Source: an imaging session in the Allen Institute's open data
# Each picture sets its own level of inhibitory activity in upper visual cortex

Near the surface of this mouse's visual cortex, inhibitory neurons rise and fall together in swings lasting tens of seconds. The swings look like changes in arousal, yet they depend as much on which picture is being flashed as on whether the mouse is running. Two thirds of the recorded cells rank eight photographs in roughly the same order. For many upper cells that order is a ranking of suppression: their apparent favourite is the picture that holds them down least.

The session holds a second surprise. For about 17 minutes, responses to repeated flashes fell by more than half while the mouse went on detecting changes. Later the mouse stopped responding for 14 minutes, and those responses hardly moved.

## The cells and the task

Cortical inhibitory neurons fall into a few families. Parvalbumin (PV) cells mainly inhibit the bodies of excitatory neurons, and somatostatin (SST) cells their dendrites. VIP cells mainly inhibit other inhibitory cells, particularly SST cells, which inhibit them in return. Layer 1 has further types, including neurogliaform cells. In this mouse, a female of nearly five months, the calcium indicator jGCaMP8s was expressed across inhibitory neurons without distinction. Every assignment of a family below is therefore a guess.

The Allen Institute imaged eight planes of primary visual cortex, each 400 µm wide and sampled about 9.5 times a second, at depths from 33 to 286 µm. This account covers 498 cell bodies with clear signals. "Upper" cells are the 188 at 33–120 µm, in layer 1 and the top of layer 2/3. "Deep" cells are the 205 at 240–286 µm, around lower layer 2/3. Activity is given as ΔF/F, the fractional rise in fluorescence over a cell's baseline.

The mouse was at a late stage of training in change detection. A photograph appeared for a quarter of a second every three quarters of a second, typically for about ten seconds, and was then replaced by another. A prompt lick after the change earned water. No flashes were omitted. Five minutes of grey screen preceded and followed the hour-long task, and a 30-second film then played ten times. Outside its long pause, the mouse caught 102 of 171 changes (60%), with a median reaction time of 0.43 s, and licked at 14% of repeats. Flash-driven cells began to respond within about 0.1 s and peaked near 0.3 s.

## 1. Most cells share one ranking of the pictures

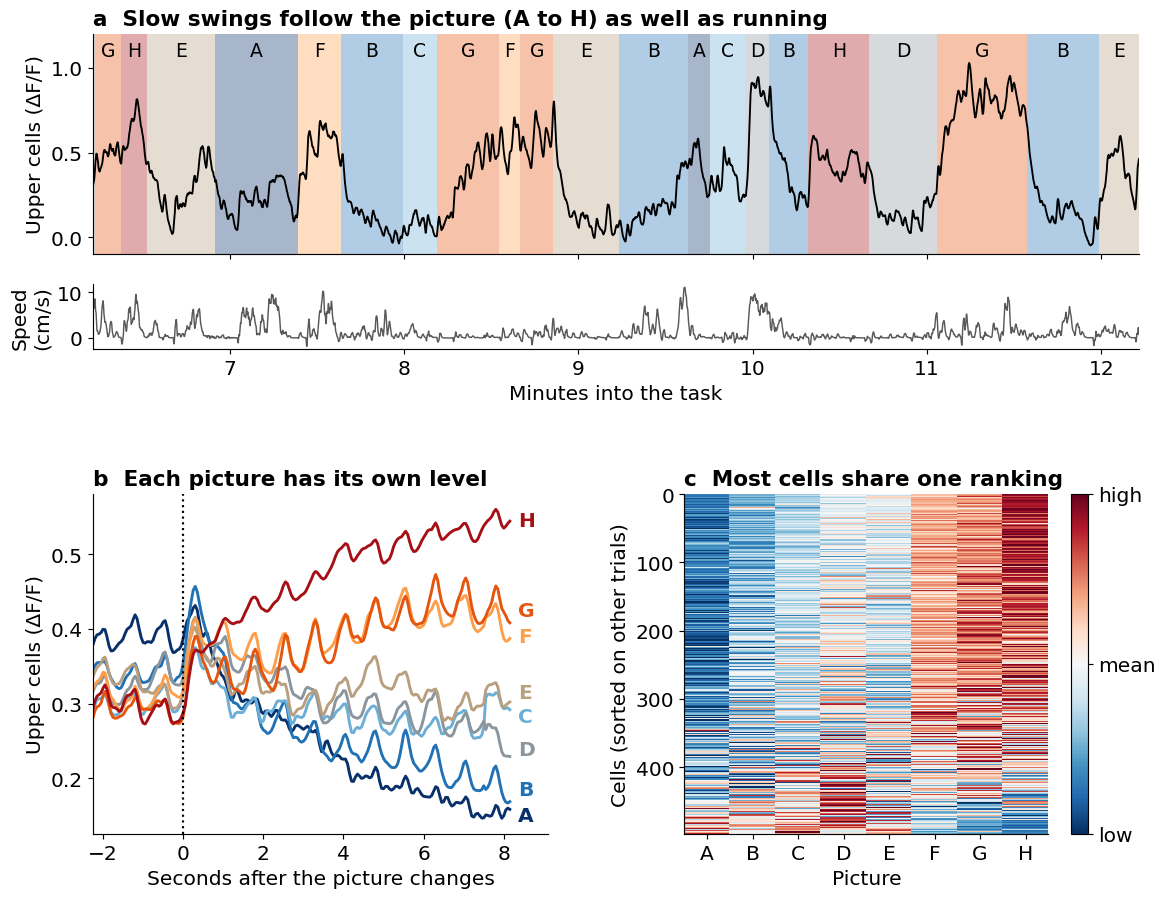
After each change, the upper cells drifted to a level characteristic of the new picture. The pictures are lettered here from A to H by that level, measured from the seventh flash onward. It ran from 0.15 ΔF/F for A to 0.52 for H. The difference, 0.37, was more than twenty times the typical upper cell's response to a single flash (0.014).

Picture identity affected the settled level of 97% of all cells, and they largely agreed with one another. In 66%, the eight levels correlated above 0.6 with the upper population's ranking, taken from other trials and other planes. Chance would give 6%. Picture A was the least favoured for 60% of cells, and H the most favoured for 46%.

The picture accounted for about 22% of the variation in the upper population's activity on held-out stretches of the task, beyond what behaviour explained. Running accounted for 20%, and licking and reward added nothing. In the deep population the balance shifted, with 15% for the picture and 47% for running.

Running and licking did not produce the ranking. Running speed did not differ between pictures (p = 0.6). With the mouse still and not licking, H gave 0.44 and A gave 0.13. A similar order held during the long pause, when no water was earned (correlation 0.77 with the rest of the task).

The upper cells approached their level with a time constant of about 3 s, and the deep cells about 1.5 s. This need not mean that the circuit gathers evidence over seconds. Responses to A and H parted within 0.2 s, and firing inferred from the fluorescence showed nearly the full difference on the first flash. Most likely the firing rate steps quickly and calcium accumulates slowly.

Such wide agreement suggests a common input. Inhibitory cells are known to pool many excitatory neighbours, so they may all be reporting something simple, such as the contrast falling on this patch of the visual field. The pictures themselves were not available to test that.

## 2. The flashed pictures suppress many upper cells

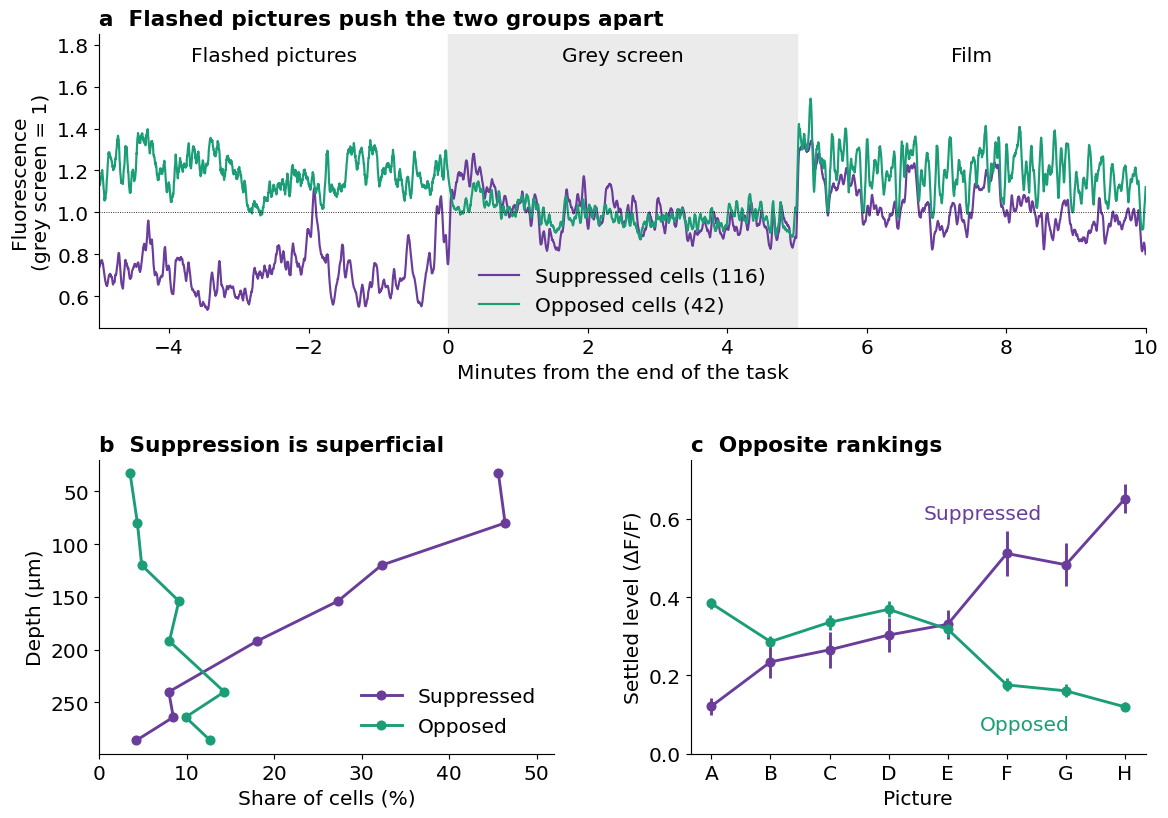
A grey screen reveals which way the pictures push. In 116 cells (23%), fluorescence was at least 10% lower during the task than during the adjoining grey period, at both ends of the hour. The median drop was 22% at the start and 25% at the end, and it was about as large with the mouse standing still. These "suppressed" cells made up 46% of those at 33 and 80 µm, 18% at 192 µm and only 4% at 286 µm.

Of the suppressed cells, 93% followed the common ranking, yet even their best picture typically left them below their grey-screen level. Early in the task, A held them 35% below it and H 10% below. Single flashes gave little hint of this, because 73 of the 116 showed a small upward blip with each one. About half (48%, against 27% of other cells) also began climbing during the grey gap before the next flash.

The film did not hold them down. During it they sat 4% above their grey-screen level and 41% above their level at the end of the task. They started 21% above grey on the first showing and slipped a little below it by the last three. Their suppression thus depends on the stimulus or its context. Familiarity, flashing and image content all differ between task and film, and this session cannot separate them.

Other work offers candidates. In this task, VIP cells are suppressed by familiar pictures, ramp up between flashes and are driven by novel pictures (Garrett and colleagues, eLife, 2020). Cells of the Sncg family are almost exclusively inhibited by gratings, and Lamp5 cells, which include neurogliaform cells, are a mixture of excited and inhibited (Bugeon and colleagues, Nature, 2022). The suppressed group probably draws on several of these types. Since they inhibit different targets, their suppression could mean either more or less inhibition for excitatory neurons.

## 3. A small, deeper group runs the other way

Forty-two cells (8%) ranked the pictures against the majority, with a correlation below −0.3. These "opposed" cells settled at 0.38 ΔF/F for A and 0.12 for H. Their reversal was reliable: of 43 cells that showed it in one half of the trials, 42 leaned the same way in the other half.

They differed in other ways too. Their median flash response was 0.083, against 0.030 in the remaining cells. The task raised their fluorescence 21–23% above the grey-screen level. They made up 12% of deep cells and 4% of upper cells, and none belonged to the suppressed group. They distinguished A from H by about 0.1 s, one imaging frame before the suppressed cells did, though faster calcium signals alone could give that lead.

An appealing guess is that these are SST cells, which are driven by large, strong stimuli and inhibit VIP and layer 1 cells. SST and VIP cells are known to have complementary contrast preferences (Millman and colleagues, eLife, 2020). Pictures that excite SST cells most would then suppress the upper cells most.

One result goes against a simple seesaw. On the grey screen, the two groups fluctuated together (correlations 0.36 and 0.57). Within stretches of the task they did so only weakly once picture and running were accounted for (0.28), and that remainder could be light borrowed from surrounding tissue. If one inhibits the other, a shared input outweighs that link when no picture is shown. The opposition appears in what the pictures do to the two groups, and no direct connection is demonstrated.

## 4. Flash responses faded for 17 minutes while the mouse kept working

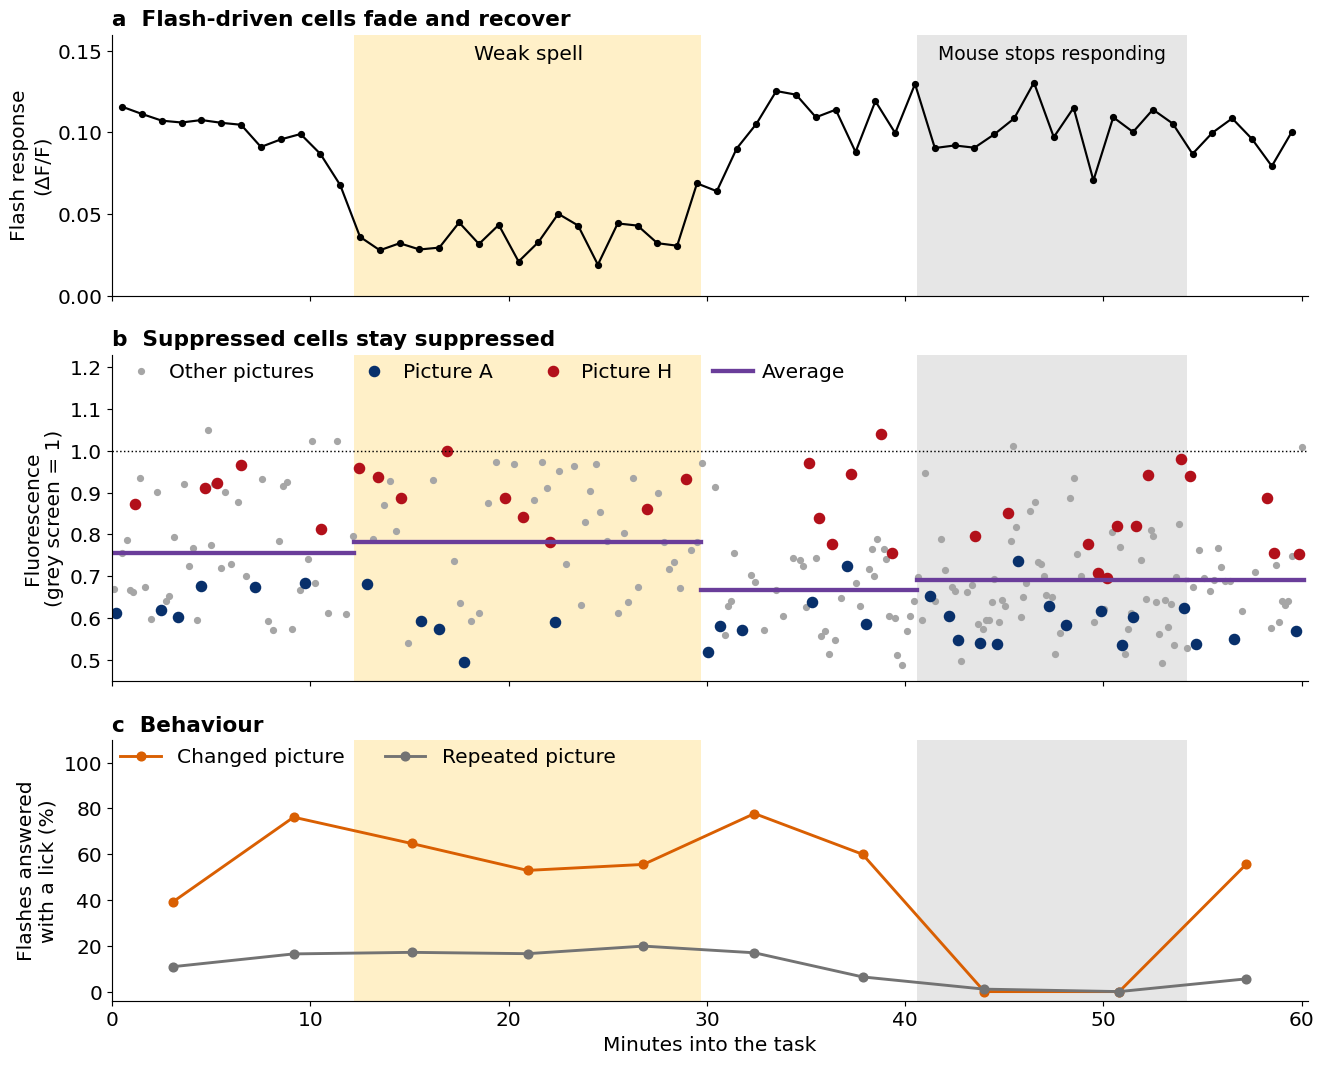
Between about minutes 12 and 30 of the task, flash responses shrank. Among 168 cells that were clearly flash-driven in the opening ten minutes, the response to a repeated picture fell from 0.107 to about 0.04 ΔF/F and then recovered to 0.103. In 160 of them it was lower during this spell than both before and after. The fall affected every picture and every plane, though the most superficial plane least.

The opposed cells lost about two thirds of their lift above the grey-screen level, but the suppressed cells were released only slightly, if at all. Allowing for slow drift in brightness, they sat about 24% below grey before the spell and 22% below during it, and picture A held them down as firmly as ever. Their clearer change came as the spell ended, when they sank to 32% below. Sustained suppression can therefore outlast much of the flash response, which a plain fading of all visual input would not readily explain.

The microscope is an unlikely cause of the spell. Average tissue brightness stayed within 1%, cells still responded strongly to running, and the focus drifted in one direction while the responses fell and returned. The fall was also present when the mouse stood still.

The mouse caught 58% of changes during the spell, against 61% in its other working periods. It did lick at more repeats (19% against 11%), so its discrimination was somewhat poorer. The cells also kept their information. Their responses to a single flash identified the picture 76% of the time during the spell and 77% before it, where chance is 12.5%. The extra response to a change was a third smaller than before the spell, but no smaller than afterwards.

The cause is unknown. A partly closed eyelid, a film of tears or a shift of gaze could alter the input, and so could a change in brain state. No eye measurements were available. Whatever it was, this patch of inhibitory cells could lose about 60% of its response to repeated flashes at modest cost to the behaviour.

The long pause, from about minute 41 to 54, gave the reverse picture. The mouse ignored 80 changes in a row, although it kept running. Flash responses were 0.102, against 0.104 in the working periods on either side. The suppressed cells stayed suppressed (30% below grey, against 31%). Neither effect of the pictures required the mouse to be responding to them.

## 5. Preferences shifted across the weak spell, then held

Over the last half hour, flash-driven cells kept their preferences as well as trial-to-trial noise allows. A cell's responses to the eight pictures correlated at a median of 0.88 between the two quarter-hours, where 0.89 would be expected with no drift. The same picture was best in 62% of cells, against 61% expected. That stability spanned the mouse's pause and its return to work.

Between the opening ten minutes and the last half hour, the correlation was only 0.63, against 0.85 expected. Just 32% of cells kept their best picture, against 55% expected. Response size therefore recovered from the weak spell, but the original preferences returned only in part. The shared ranking moved too: until the spell ended, F and G left the upper cells about as active as H did, and later H stood alone.

This could be plasticity, but a lasting shift in eye position would do the same by placing different parts of each picture over the cells' receptive fields. The focus also moved by 2–11 µm during the session, but preferences shifted about as much in the deep planes, where it moved least. The timing makes a single disturbance more plausible than steady drift in the circuit.

## 6. Running lifts nearly every cell, for different lengths of time

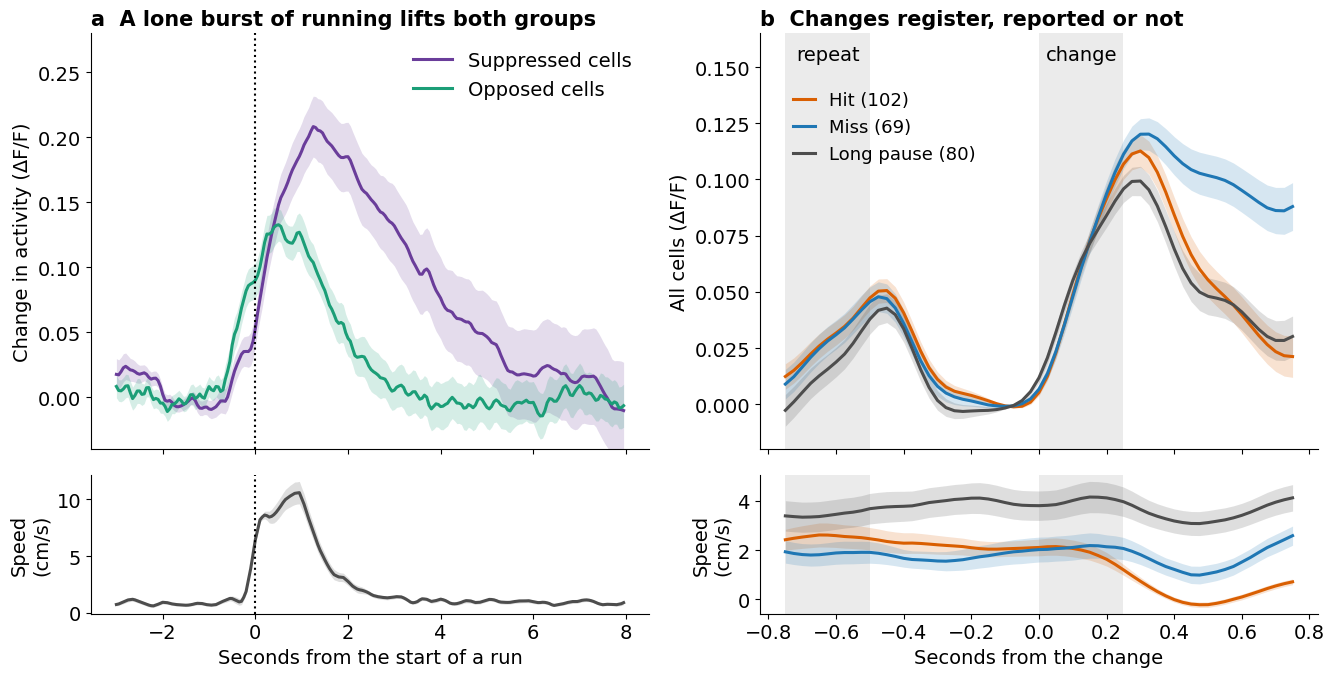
This mouse ran in bursts, typically lasting 1.3 s, and exceeded 5 cm/s for only 14% of the task. Across 159 starts, 462 cells (93%) increased their activity and only five decreased it. The median rise, about 0.135 ΔF/F, was nearly the same in upper and deep cells. Running also enlarged the flash response of flash-driven cells about 1.5-fold, with an increase in 92% of them.

Each cell's reaction was largely its own trait. On the grey screen, with only 40 starts, 73% of cells rose and 3% fell, and the size of a cell's response matched that during the task (rank correlation 0.77).

The groups that pictures drove apart were both lifted by running, but on different time scales. After 62 lone bursts, with no further run for several seconds, opposed cells fell halfway back from their peak in 1.2 s, whereas suppressed cells took 2.2 s. Slow calcium clearance could explain this, as could lingering excitation by acetylcholine or noradrenaline. The broad rise agrees with reports that locomotion raises VIP, SST and PV activity together during visual stimulation (Pakan and colleagues, eLife, 2016). Movement and the arousal that accompanies it are good candidates for the shared input that makes the two groups fluctuate together.

## 7. The cells register a change whether or not the mouse reports it

A changed picture evoked 0.089 ΔF/F across the population, against 0.033 for the preceding repeat. The response was larger in 391 cells (79%) and smaller in only one. Suppression near the surface did not prevent this, since 80% of upper cells showed the increase. The probable mechanism is adaptation: repeated pictures weaken the inputs they use, and a new picture recruits fresh ones.

The early response did not predict the choice. It was 0.090 on hits and 0.094 on misses, and allowing for the pictures involved revealed no reliable difference (p = 0.26). During the long pause it was still 0.082. Against comparable working trials that was a reduction of about 15% (p = 0.02), so engagement may add a little. After half a second, activity was 0.06 lower on hits than on misses, but the mouse halted to lick, and running and picture explained most of that gap.

What did predict the choice was the picture. The mouse caught all 21 changes to B but only 4 of 19 to F and 7 of 24 to H. More suppressive pictures tended to be caught more often, but with eight pictures the trend is inconclusive (correlation −0.60, p = 0.12). Picture D was fairly suppressive and usually missed, while G was weakly suppressive and usually caught.

This bias creates something that resembles a reward signal. Three to six seconds after a change, upper cells stood 0.18 ΔF/F lower on hits than on misses, relative to where they began. About half of that gap came from which pictures were involved. The remainder, 0.05–0.10 depending on how running and the weak spell are allowed for, was not consistently significant. Reward may quiet these cells slightly, but the session does not establish it.

## How far this goes

These results come from one patch of cortex in one mouse, without pupil measurements or cell identities. A picture-dependent change in pupil size or arousal could contribute to the slow levels. Many cells also brightened or dimmed considerably as the focus drifted, so levels compared across tens of minutes are approximate.

The mesh of labelled processes around the cell bodies carried the same picture ranking, so some agreement between cells could be borrowed light. Subtracting that surrounding signal in full reduced the share following the common ranking only from 66% to 61%, and all 116 suppressed cells remained suppressed. The small single-flash blips of upper cells were less robust and often changed sign.

Changes in blood volume can also alter fluorescence in this kind of imaging (Yogesh and colleagues, eLife, 2025), and may add to the slow signals. They would not readily explain differences that appear within 0.2 s, or intermingled cells moving in opposite directions. The firmest conclusion is that the sustained activity of these inhibitory cells depends strongly on the particular picture, and that near the surface much of that dependence is suppression.

